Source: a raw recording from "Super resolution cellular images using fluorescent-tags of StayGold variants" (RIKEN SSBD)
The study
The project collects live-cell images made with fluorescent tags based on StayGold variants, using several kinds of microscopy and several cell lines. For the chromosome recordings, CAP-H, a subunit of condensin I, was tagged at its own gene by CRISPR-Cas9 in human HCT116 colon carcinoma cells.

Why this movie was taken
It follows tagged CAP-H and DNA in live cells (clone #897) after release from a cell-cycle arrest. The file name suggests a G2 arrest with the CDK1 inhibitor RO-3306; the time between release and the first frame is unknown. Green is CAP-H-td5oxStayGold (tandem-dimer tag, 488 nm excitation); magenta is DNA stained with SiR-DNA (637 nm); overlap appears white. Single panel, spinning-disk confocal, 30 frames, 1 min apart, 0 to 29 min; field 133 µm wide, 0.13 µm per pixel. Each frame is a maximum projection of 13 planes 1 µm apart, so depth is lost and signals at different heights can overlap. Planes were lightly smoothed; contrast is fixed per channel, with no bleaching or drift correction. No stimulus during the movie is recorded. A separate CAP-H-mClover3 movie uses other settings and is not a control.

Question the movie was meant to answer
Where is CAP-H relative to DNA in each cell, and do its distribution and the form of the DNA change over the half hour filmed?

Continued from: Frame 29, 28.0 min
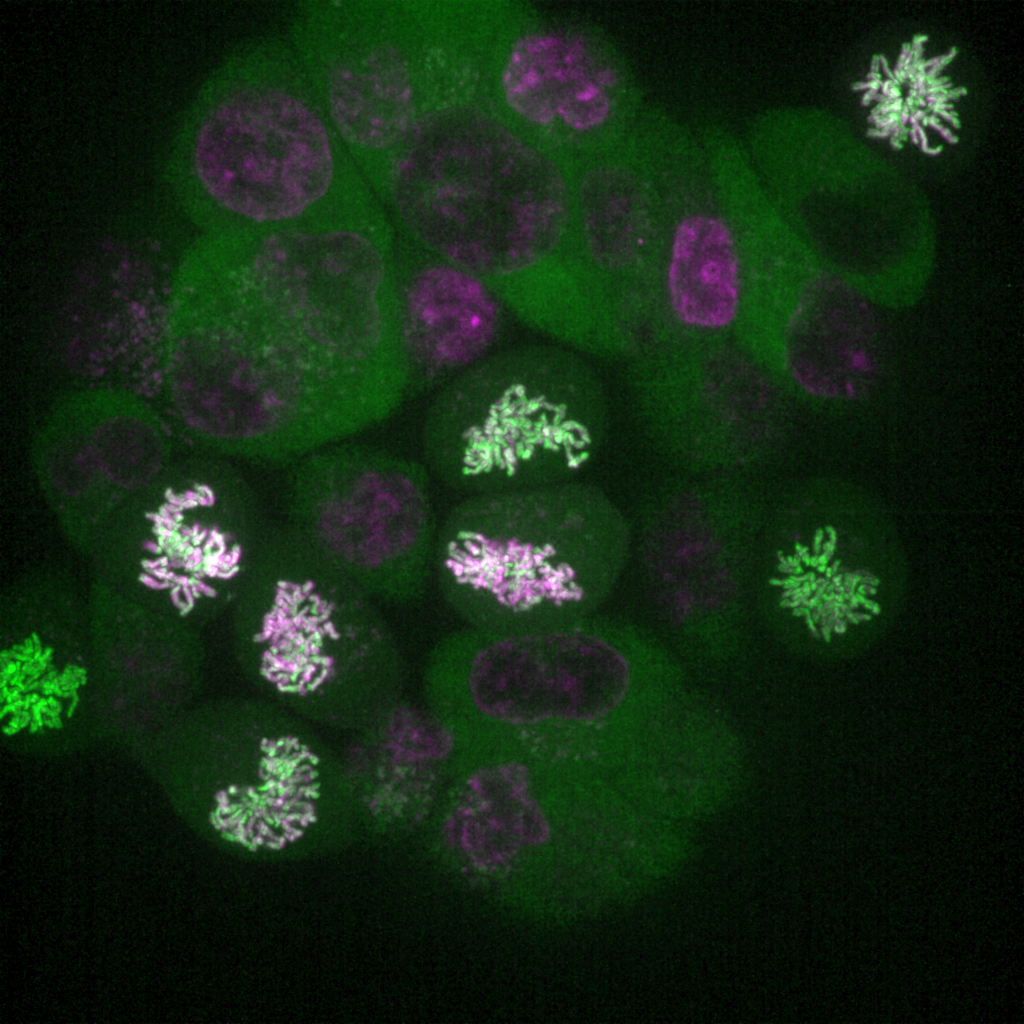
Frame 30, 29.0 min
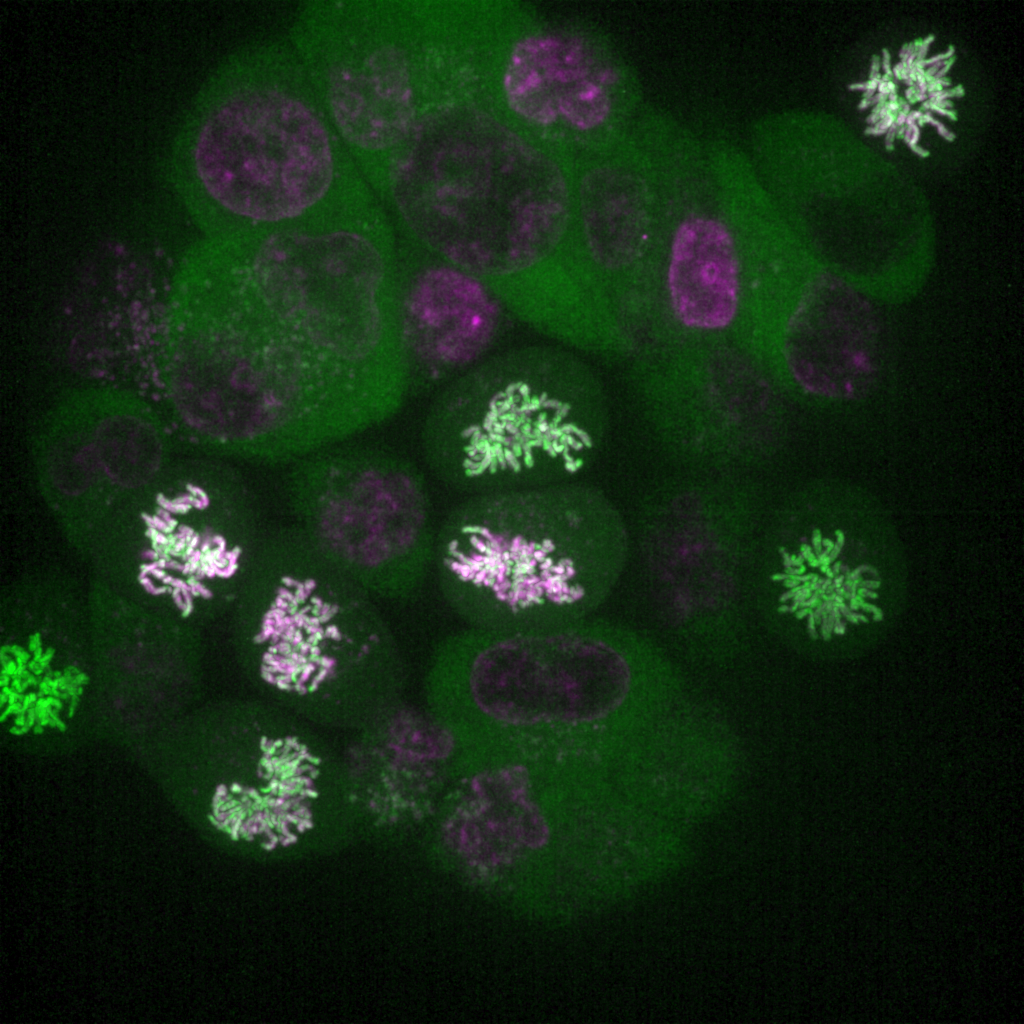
Eight cells end the movie in prometaphase, still moving chromosomes without separating them. Over this last minute the changes are small: the lower central cell's chromosomes loosen, with one long arm swinging free at the end of the cluster, and the crescent's notch in the angular cell deepens slightly. Both fit spindle forces, probably microtubule capture and pushing on arms, acting on rods that are already compact. The first cell remains a rosette with an irregular central gap, at least 29 min after loading began, so anaphase has not been triggered.

CAP-H stays on the rods in all eight cells while their cytoplasm remains dim, at about half its starting level. In isolated rods CAP-H is about 0.7 to 0.8 µm across, only slightly narrower than the DNA at 0.75 to 0.9 µm. That agrees with a complex gathered toward the chromatid axis, but far-red light also blurs more, so this alone does not prove it. Across the half hour, cells shifted CAP-H from cytoplasm to chromosomes within minutes, after visible DNA condensation had begun. Condensin I therefore probably refines and stiffens chromosomes already started by other factors, though no depletion tests this here. Interphase-like nuclei still exclude it.

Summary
Condensin I works under compartment control in these cells: CAP-H waits in the cytoplasm through interphase and most of prophase, then moves onto chromosomes that have already begun to condense. At 0 min only the upper-edge cell showed a trace of CAP-H on its DNA. Seven more cells followed, with first spots at about 5, 10, 13, 15, 15, 17 and 20 min. In each of these seven, the CAP-H shadow over the nucleus first filled in over several minutes; then CAP-H gathered on the DNA threads, and the cytoplasm lost about 40 to 50% of its signal. Interphase cytoplasm did not fade alongside, so an existing pool was redistributed. Nuclear envelope breakdown probably opened the way, with CDK1 phosphorylation helping, but neither was labelled. Roughly 6 to 10 min after the first spots, the rounded DNA mass opened into separate rods with projecting arms, probably under spindle forces. By 29 min all eight cells were in prometaphase and none had separated its chromatids. Other cells stayed interphase-like.

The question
The movie answers clearly where CAP-H is and that both CAP-H and DNA change. At 0 min CAP-H is cytoplasmic in all but the upper-edge cell, where entry has begun. The 8, 16 and 24 min frames show successive cells moving it onto DNA, and at 29 min it marks rods in eight cells while interphase-like nuclei still exclude it. DNA goes from granular or thread-like chromatin to separate rods, and its projected area falls to about 55 to 80% of the start. The cause is only partly answered. Thread-like DNA precedes visible CAP-H, for example in the angular lower cell at 16 min, but without depletion CAP-H's contribution is untested, and projection could hide weak early signal. CAP-H rods are only slightly narrower than the DNA, so axial confinement is not resolved. Anaphase and mitotic exit are not covered.

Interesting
1. The first cell stays in prometaphase at least 29 min after loading began, as a rosette. It may be slow to satisfy the spindle checkpoint, perhaps from arrest, tagging or light dose. I am unsure, since the movie ends early. Label tubulin and centromeres, and film longer with untagged and low-light controls.

2. CAP-H over the nucleus climbs for about 4 to 6 min before it matches the cytoplasm, and in the angular cell it rises before any pattern appears on the DNA. The envelope may leak before it is lost, or a little condensin I may enter in prophase, as a minor fraction on prophase chromosomes in other work would allow (PMC6028534). My confidence is moderate, because the projection mixes in overlying cytoplasm as cells round. Measure CAP-H in single planes alongside an envelope marker, an inert dye and a CDK1 activity sensor.

3. The strongly lobed nuclei at the colony's upper and lower sides did not enter mitosis. Earlier division errors may have left them arrested or out of G2, but few cells were seen, so my confidence is low. Test with a FUCCI cell-cycle reporter, p53/p21 staining and tracking from before the arrest.

